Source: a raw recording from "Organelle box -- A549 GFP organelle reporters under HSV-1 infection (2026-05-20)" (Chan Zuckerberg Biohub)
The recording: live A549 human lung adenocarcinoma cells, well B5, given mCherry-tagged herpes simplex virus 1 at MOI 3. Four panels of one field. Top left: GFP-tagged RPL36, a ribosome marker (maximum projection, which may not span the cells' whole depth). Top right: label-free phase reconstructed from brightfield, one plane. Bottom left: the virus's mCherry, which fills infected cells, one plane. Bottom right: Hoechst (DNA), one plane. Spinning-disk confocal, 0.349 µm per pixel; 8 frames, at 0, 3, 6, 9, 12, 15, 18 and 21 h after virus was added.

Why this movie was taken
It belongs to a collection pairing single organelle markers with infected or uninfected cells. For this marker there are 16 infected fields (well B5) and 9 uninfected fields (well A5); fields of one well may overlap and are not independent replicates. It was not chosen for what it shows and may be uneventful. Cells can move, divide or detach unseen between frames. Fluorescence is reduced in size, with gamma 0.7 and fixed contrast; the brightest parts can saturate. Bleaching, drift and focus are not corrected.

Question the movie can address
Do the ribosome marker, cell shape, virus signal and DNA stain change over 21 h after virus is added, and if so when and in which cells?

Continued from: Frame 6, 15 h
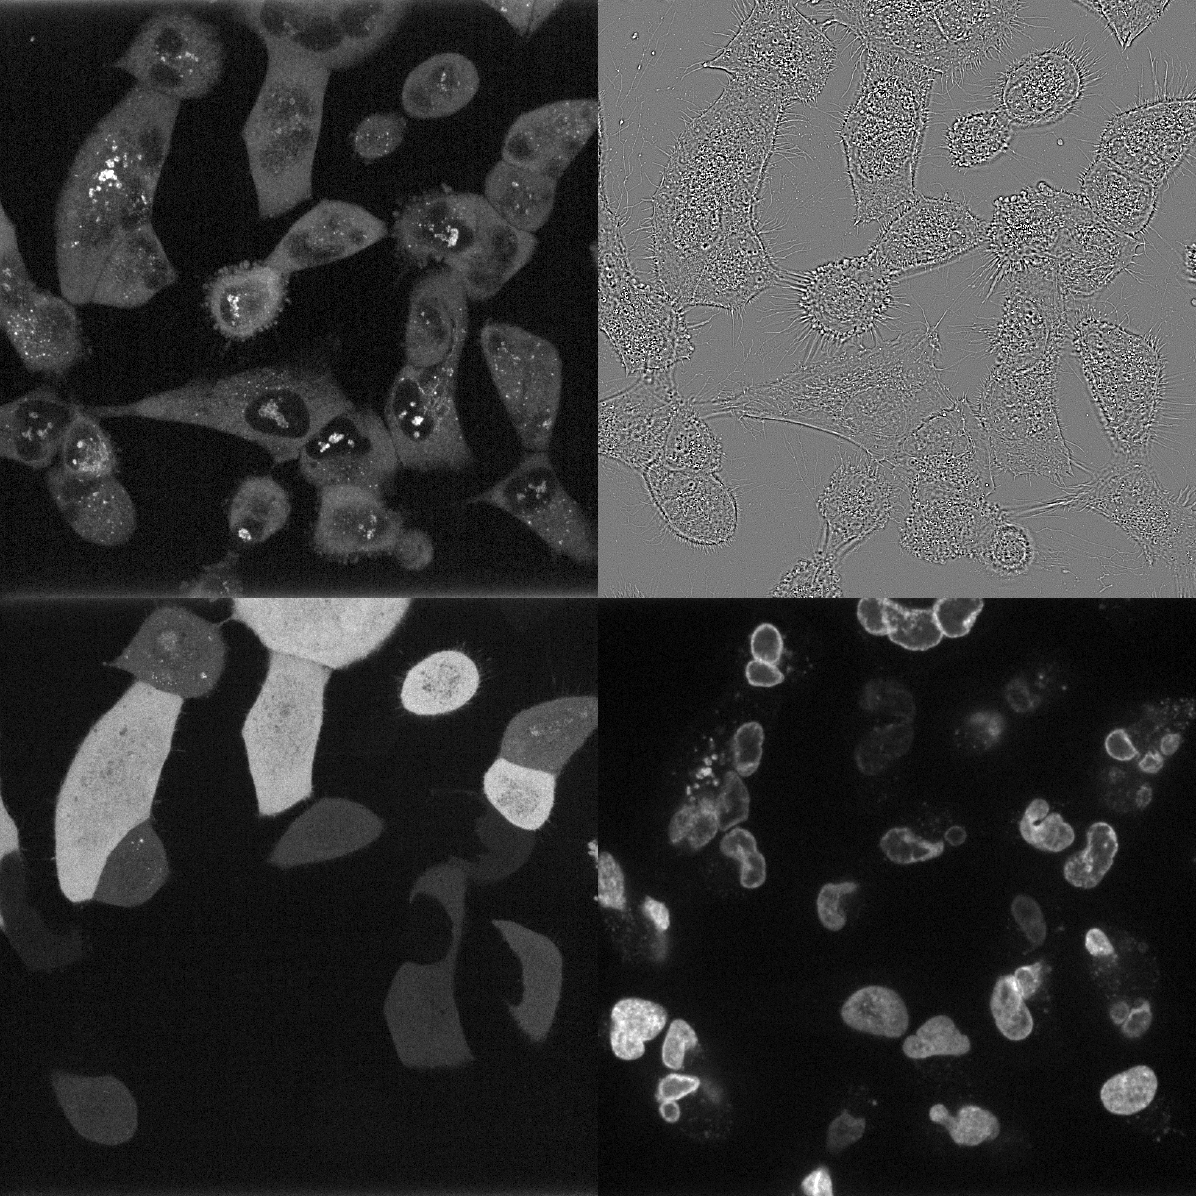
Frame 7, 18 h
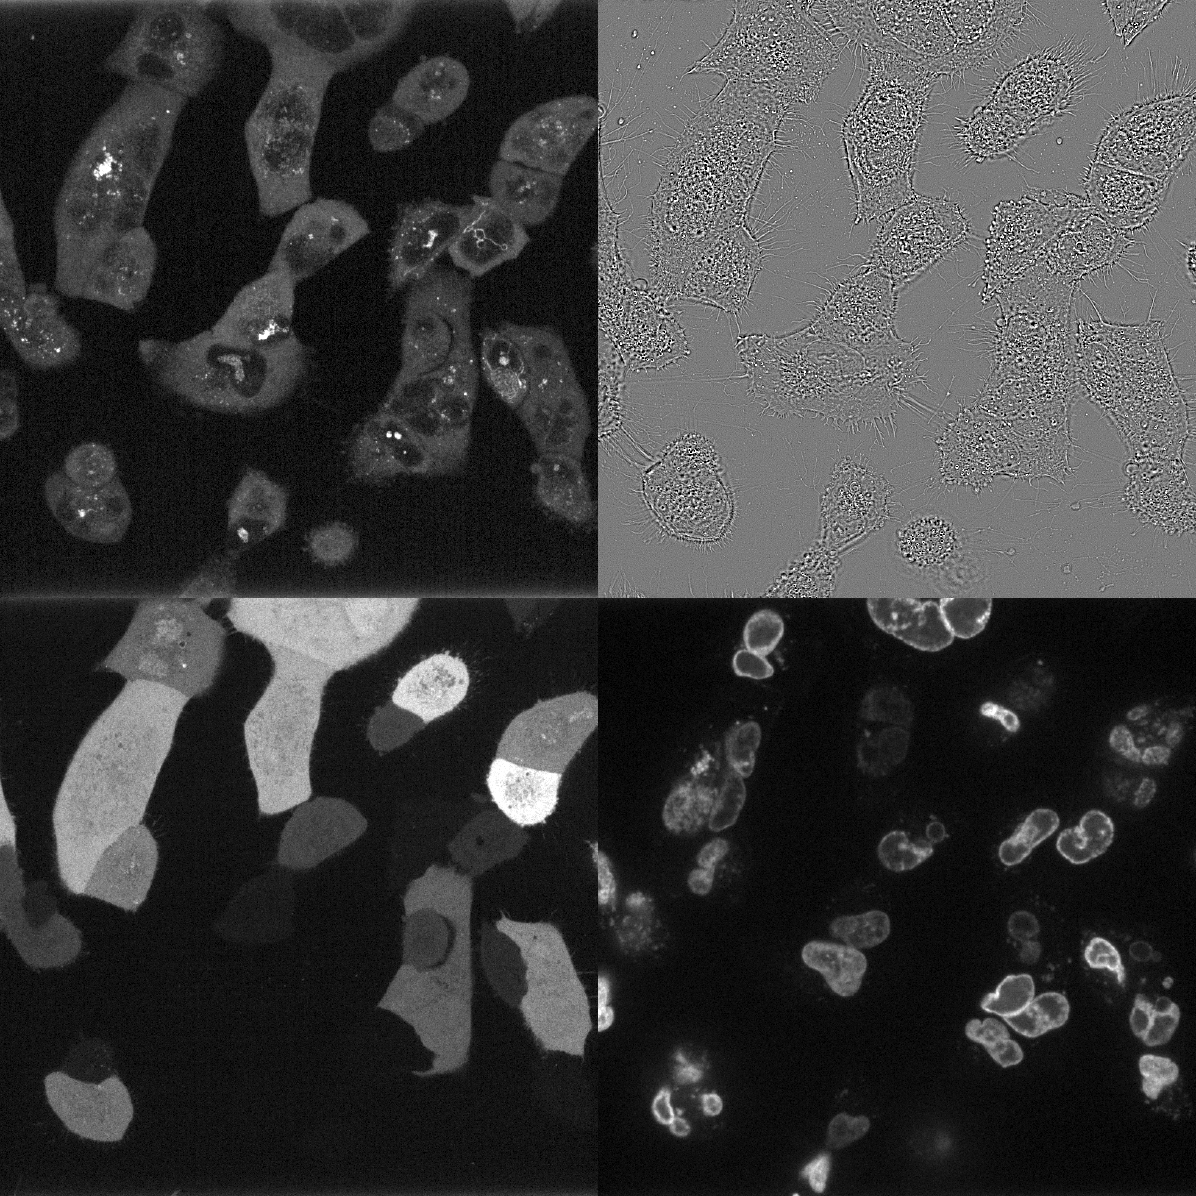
Viral gene expression is now recruiting late cells while the earliest-infected cells have stopped brightening. mCherry in the top multinucleate, upper-centre and granule-bearing cells is level with 15 h, within about 4%, so synthesis now only balances loss or bleaching, but it climbs in two right-hand cells. Signal strengthens in neighbours of lit cells, including the blebbing upper cell, whose chromatin is sharp and compact, and the cell enclosed at lower right. Their sharp brightness steps argue against cytoplasmic mixing at those borders. Delayed expression from the original inoculum or local spread could both explain the timing; in Vero cells at MOI 5, onset already varied by more than 3 h between cells (PMC5671993).

Two faintly positive right-hand cells now carry RPL36 threads. In one, a looping strand crosses the nucleus and runs on past its edge toward the cell margin; in the other, a rim surrounds the nucleus and joins a dense cytoplasmic mesh. Threads reaching the cytoplasm do not fit nucleolar material alone. They resemble the meshes seen earlier in other faintly lit or not-yet-lit cells, so RPL36 probably gathers briefly on endoplasmic reticulum or filaments early in viral expression.

Rounding can reverse: the spiky central cell has re-spread, with mCherry barely detectable. Its flat neighbour stays negative, with a dark nucleoplasm and ribbon-like nucleolus.

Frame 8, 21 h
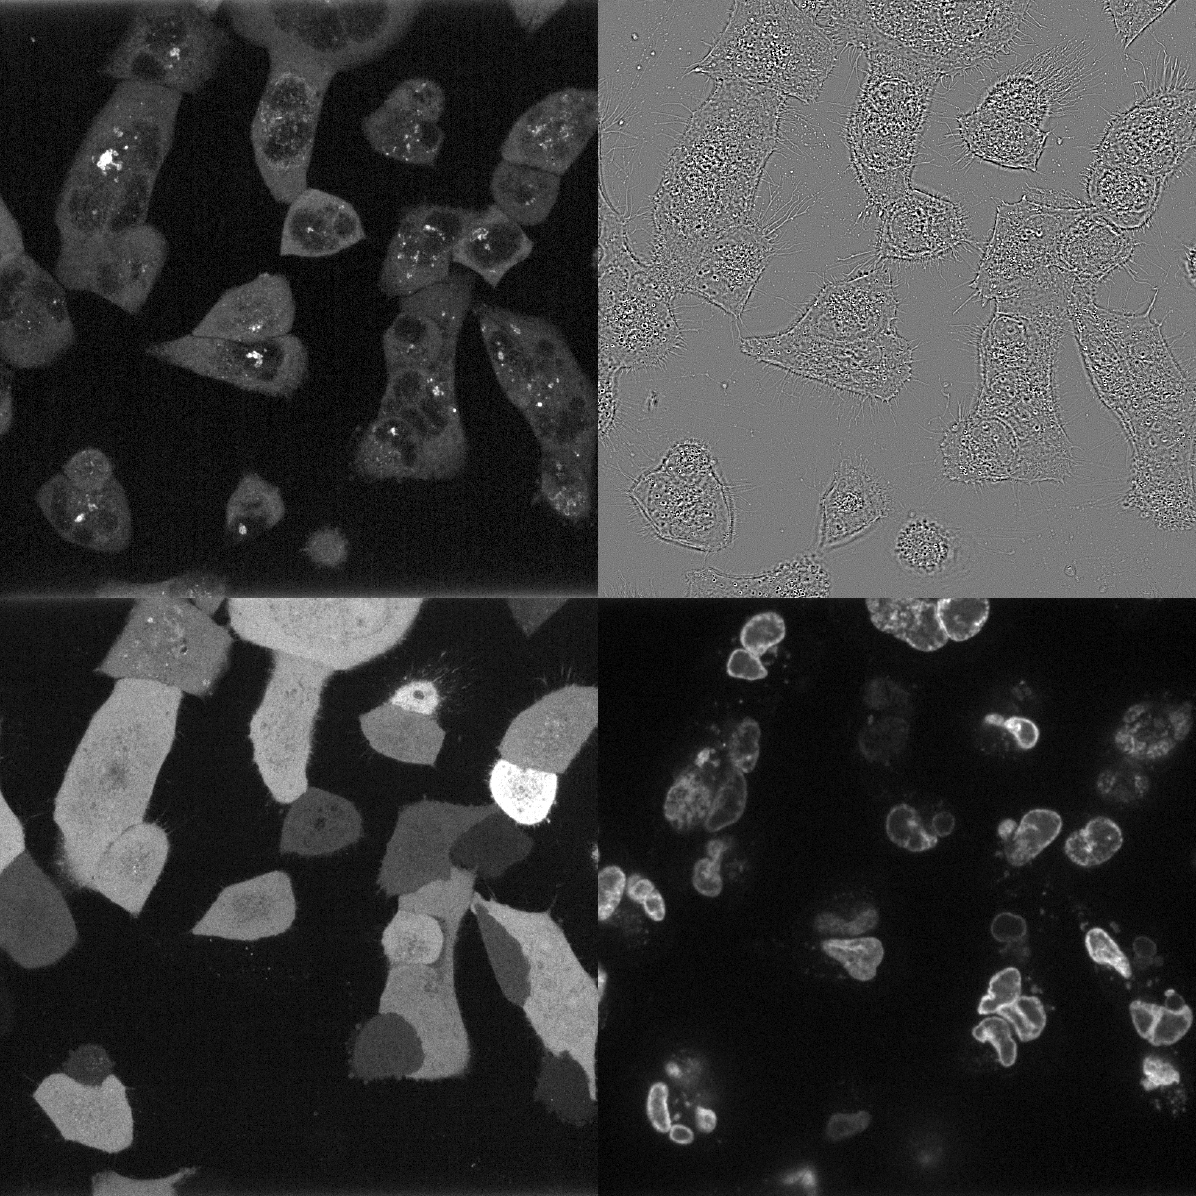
Viral expression is still reaching late cells, while the early mCherry-filled cells stay near a plateau. The re-spread central cell lights up strongly, and signal rises in cells that were negative or barely positive at 18 h, including one beneath the lower-right cell. The apparently enclosed cell, dimmer than its host at 18 h, is now brighter across a sharp border, so it is making its own reporter rather than sharing cytoplasm; engulfment and overlap both remain possible. The third nucleus beside the lower-right pair lies in its own fainter cell, whereas the pair still shares one even mCherry fill, as expected after fusion.

The RPL36 threads and mesh of the right-hand cells have given way to compact clumps and puncta, so they were transient here too, like the earlier meshes. The flat central cell contracts, its ribbon-like nucleolus becoming a compact bright cluster and its nucleus folding, with at most a trace of mCherry; early infection or stress could explain this. The brilliant upper cell has pulled back, trailing retraction fibres, as its neighbour brightens and spreads.

At 21 h, cytoplasmic RPL36 persists, though dimmer than at the start, and a few small cells carry little or no mCherry, so takeover is asynchronous and incomplete.

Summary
HSV-1 reprograms these lung carcinoma cells asynchronously while using ribosomes the cells built earlier. At 0–3 h the cells are flat, with RPL36 in the cytoplasm and in bright nucleoli, its pre-60S assembly sites, and chromatin fills the nuclei. At 6 h a few cells contract, and mCherry is just detectable in three cells, one of them contracted. Viral expression becomes clear at 9 h in upper cells, one of which appears to have formed by fusion of three. By 12 h retraction is widespread and some nuclei hollow, chromatin gathering at the rim, probably because viral replication compartments displace it. By 15 h bright nucleoli have faded in several of these cells, suggesting impaired ribosome assembly, while cytoplasmic RPL36 persists; this shows that ribosomal protein remains, not that it is translating. Between 12 and 18 h several cells with little or no mCherry pass through a transient RPL36 mesh around the nucleus. From 15 to 21 h, lower and central cells light up while the earliest-positive cells level off. Late onset could reflect delayed expression from the inoculum or secondary spread. At 21 h rim-like chromatin is common, nucleolar RPL36 is often reduced to scattered puncta, and a few cells carry little or no mCherry.

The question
Yes for all four readouts, and uninfected fields tie the changes to the infected well. Cell shape: a few cells contract at 6 h, most by 12–15 h; cell cover falls from 92% at 3 h to 40% at 21 h, but rises to 94–98% in three uninfected fields. mCherry: traces at 6 h, clear from 9 h, about 90% of cell area by 21 h; absent from uninfected fields. Chromatin: hollowing starts at 9 h in the right-hand cell and spreads from 12 h; rim-weighted nuclei make up 18 of 61 measurements at 12–21 h against 8 of 284 uninfected. RPL36: nucleoli dim from 12 h in infected cells yet stay bright in mCherry-negative ones and in uninfected fields. Cytoplasmic RPL36 falls about 33% by 21 h here and 27–28% in two other infected fields, against 14–15% in uninfected ones. The excess, seen mainly after 15 h, is beyond the dimming in uninfected fields, but thickness and a maximum projection prevent converting it to ribosome loss. Three-hour gaps and one well per condition limit timing and inference.

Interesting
1. The upper-centre cell (6 versus 9 h) and central granular cell (6 versus 12 h) contracted before visible mCherry, whereas the left and lower-left cells already carried a trace when first seen contracted. Early viral proteins may weaken adhesion before the reporter accumulates. Uninfected fields keep spreading, so generalised retraction is infection-linked, but single early cells could be stressed. Test with an immediate-early reporter and UV-inactivated virus.

2. The top-left cell's chromatin hollowed while its mCherry was faint and its nucleolus still bright; the nucleolus faded later. In Vero cells, enlarging replication compartments push chromatin outward but exclude the nucleolus (PMC6832731), and HSV-1 redistributes nucleolar proteins (PMC3019417). Moderate confidence, from one cell and one Hoechst plane. Test with ICP8 and fibrillarin imaging in 3D and nascent rRNA labelling.

3. RPL36 briefly forms a nuclear rim and cytoplasmic mesh in the top-left (12 h), lower-right and lower-left (15 h) and two right-hand cells (18 h), gone by the next frame. It recurs in another infected field and was not seen in the uninfected frames examined. Ribosomes on endoplasmic reticulum, or RPL36 aggregating on filaments, could explain it. Test with membrane, microtubule and second ribosomal-protein markers.

4. Fusion is probable but selective: the granule-bearing cell and lower-right pair share even mCherry, and another infected field shows similar merging, while sharp steps persist between other touching cells and an enclosed cell overtakes its host's brightness at 21 h. Test with membrane labels and mixed two-colour cells.

